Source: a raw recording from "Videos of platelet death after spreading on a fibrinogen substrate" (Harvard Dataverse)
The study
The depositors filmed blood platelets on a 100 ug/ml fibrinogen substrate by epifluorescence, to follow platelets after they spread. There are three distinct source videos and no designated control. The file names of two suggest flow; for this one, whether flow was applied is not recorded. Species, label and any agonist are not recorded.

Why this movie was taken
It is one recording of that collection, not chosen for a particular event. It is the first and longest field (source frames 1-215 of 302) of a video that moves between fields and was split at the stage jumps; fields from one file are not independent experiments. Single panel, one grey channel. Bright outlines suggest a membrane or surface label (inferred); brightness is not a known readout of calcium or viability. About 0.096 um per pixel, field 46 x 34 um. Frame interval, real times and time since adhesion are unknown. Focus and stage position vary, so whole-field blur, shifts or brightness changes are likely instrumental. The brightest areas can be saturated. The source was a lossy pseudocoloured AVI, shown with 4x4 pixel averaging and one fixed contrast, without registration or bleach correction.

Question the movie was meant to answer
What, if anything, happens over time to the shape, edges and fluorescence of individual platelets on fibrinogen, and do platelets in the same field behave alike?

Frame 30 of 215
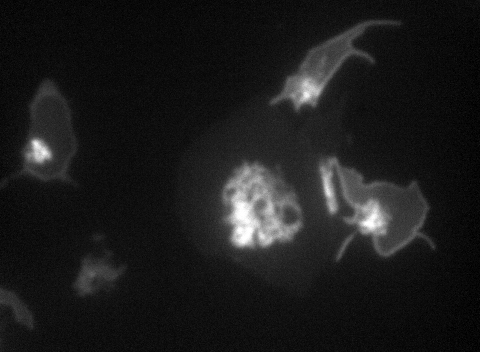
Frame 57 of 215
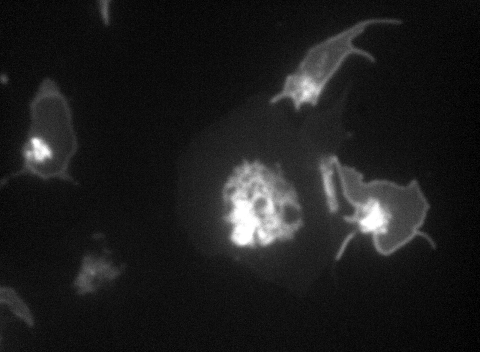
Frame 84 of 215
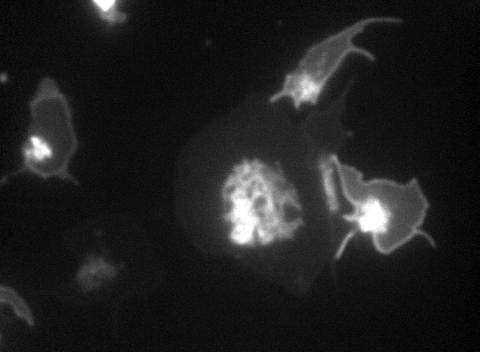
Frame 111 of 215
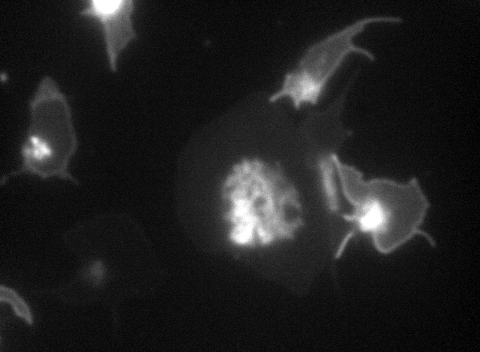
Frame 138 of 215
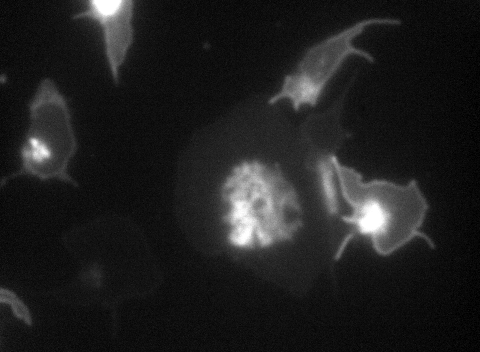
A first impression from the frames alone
A brighter cap advances steadily inward behind a fixed outer edge. Seen: a small cap at the narrow end deepens from roughly 1.3 to 3.1 µm while the outer contour stays in place. Its inner border stays distinct, and in late sharp frames it looks curved and slightly textured around a rounded dim area. Known: retraction normally moves the cell's outer edge, which does not happen here. Inference: a membrane fold creeping back, a lamella thickening, a ventral membrane peeling from the glass, or label gaining access beneath the cell from its edge could each give an inward front. The slow, one-directional course differs from the intermittent movement of other margins.

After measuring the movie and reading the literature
A bright zone creeps inward under fixed platelet edge
At one end of one platelet spread on fibrinogen, a zone about twice as bright as the rest of the flat cell sheet advanced slowly inward, deepening from about 1.2 to 3.1 micrometres, while the cell's outline stayed where it was; the cause is untested.

What cannot be decided comes first. The label and frame interval are unknown and nothing here images the contact with the glass, so the cause is inference. The finding is one front, at one end of one platelet.

A spread platelet is a flat sheet of two membranes, one facing the medium and one stuck to fibrinogen. When such a cell withdraws, its outline normally moves. Here it does not. The left-hand platelet begins with a small brighter cap at its narrow end, and the cap's inner border travels inward while the tip stays put. Depth grows from 1.21 to 3.07 um, about 8 nm per frame, with the tip steady to 0.06 um. Growth starts by about frame 13 and slows between frames 80 and 160.

The raw movie was averaged 4x4, compressed and not registered; could that have made it? Registering on the cell or on its neighbours gives the same advance. Depth does not follow focus. My first blur test was capped by its own window and is withdrawn; repeated properly, added blur shifts depth by at most 0.1 um. Other margins of the same cell stay at 0.5-0.6 um, and local background correction leaves the stepwise brightening intact. Pixel averaging and compression cannot easily move one border by 1.9 um and leave the others. The excerpt ends with the front still inside the cell, so its end point is unseen.

Rows step from about 1x to about 2x interior brightness in turn. A pattern inside the cap stays in place once formed while the border moves on, which argues against a creeping fold or overlapping cell.

The leading inference (0.35) is an underside that separates, or opens to a surface label, from one end. Several measurements go against it: the step reaches 2.4-2.6, the tip nearest the medium is dimmest, other margins do not advance, and the whole sheet brightens too. Close behind (0.32) is a body drawing back and leaving membrane stuck to its footprint, as the patchy margins of other cells suggest; one platelet becomes a net within an almost unchanged outline, though abruptly. Local thickening is third (0.23).

It was found in none of five other movies: two bright-rimmed cells are mostly static, and three views are too short.

The record does not mention it. The nearest paper opened, PMC5500533, shows waves running along platelet edges and changing direction; an inward, one-way border behind a fixed edge is what is left as new. Only open papers were searched, in passages, and the allowance ran out. Interference reflection plus a soluble dye would separate peeling from withdrawal.

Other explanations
1. The rounded dim body draws back and leaves crumpled membrane stuck to the old footprint; 0.32. For: smooth rounded bodies bordered by patchy membrane are seen in other cells; one spread platelet becomes a net in an almost unchanged outline between frames 12 and 15; stationary texture. Against: only faint texture here, main bright body does not shift, the filmed net forms abruptly. No test here separates it from the best explanation.
2. Local thickening, swelling or membrane accumulating; 0.23. For: inner cap brightest, factor above 2, tip dim. Against: sharp border with a near-plateau behind it.
3. Fold creeping back; 0.04. Against: outer edge fixed, texture does not travel with the border.
4. Second overlapping cell; 0.02. Against: no entering outline, fixed texture, cap begins at the cell's own rim.
5. Instrument or processing; 0.02. Against: two registrations, focus, corrected blur test, local background and same-cell control margins.
Remainder 0.02.

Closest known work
Nearest: PMC5500533 (opened in passages). Topography imaging of spread human platelets shows lamellipodial waves under thrombin. Same: moving features in an already spread platelet. Differs: waves run along the edge, sporadically change direction and only temporarily cover substrate. Left as new: a one-way inward border behind a fixed edge, in one cell.
PMC6012506 (opened in passages): platelets on collagen balloon, procoagulant-spread and vesiculate with annexin V accumulating. Differs: collagen; no inward front in the passages read.
PMC7281675 (opened in passages): interference reflection maps attachment and detachment of platelets spreading on fibrinogen and collagen IV. Differs: early spreading; no slow peeling front in the passages read.
PMC12355061, PMC5459805 and PMC7177543 were seen as openings only; none describes this.

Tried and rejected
Focus, drift, shared brightening, scattered light from the bright arriving platelet, saturation and repeated frames as causes. Fold or second cell. General rim widening in this cell. The same front in two cells of the flow movies: not found. My first blur test is withdrawn as capped by its window and replaced by a check. The 1.4x threshold cap area was too noisy before frame 60 to use. Linear against square-root-of-time advance could not be separated.

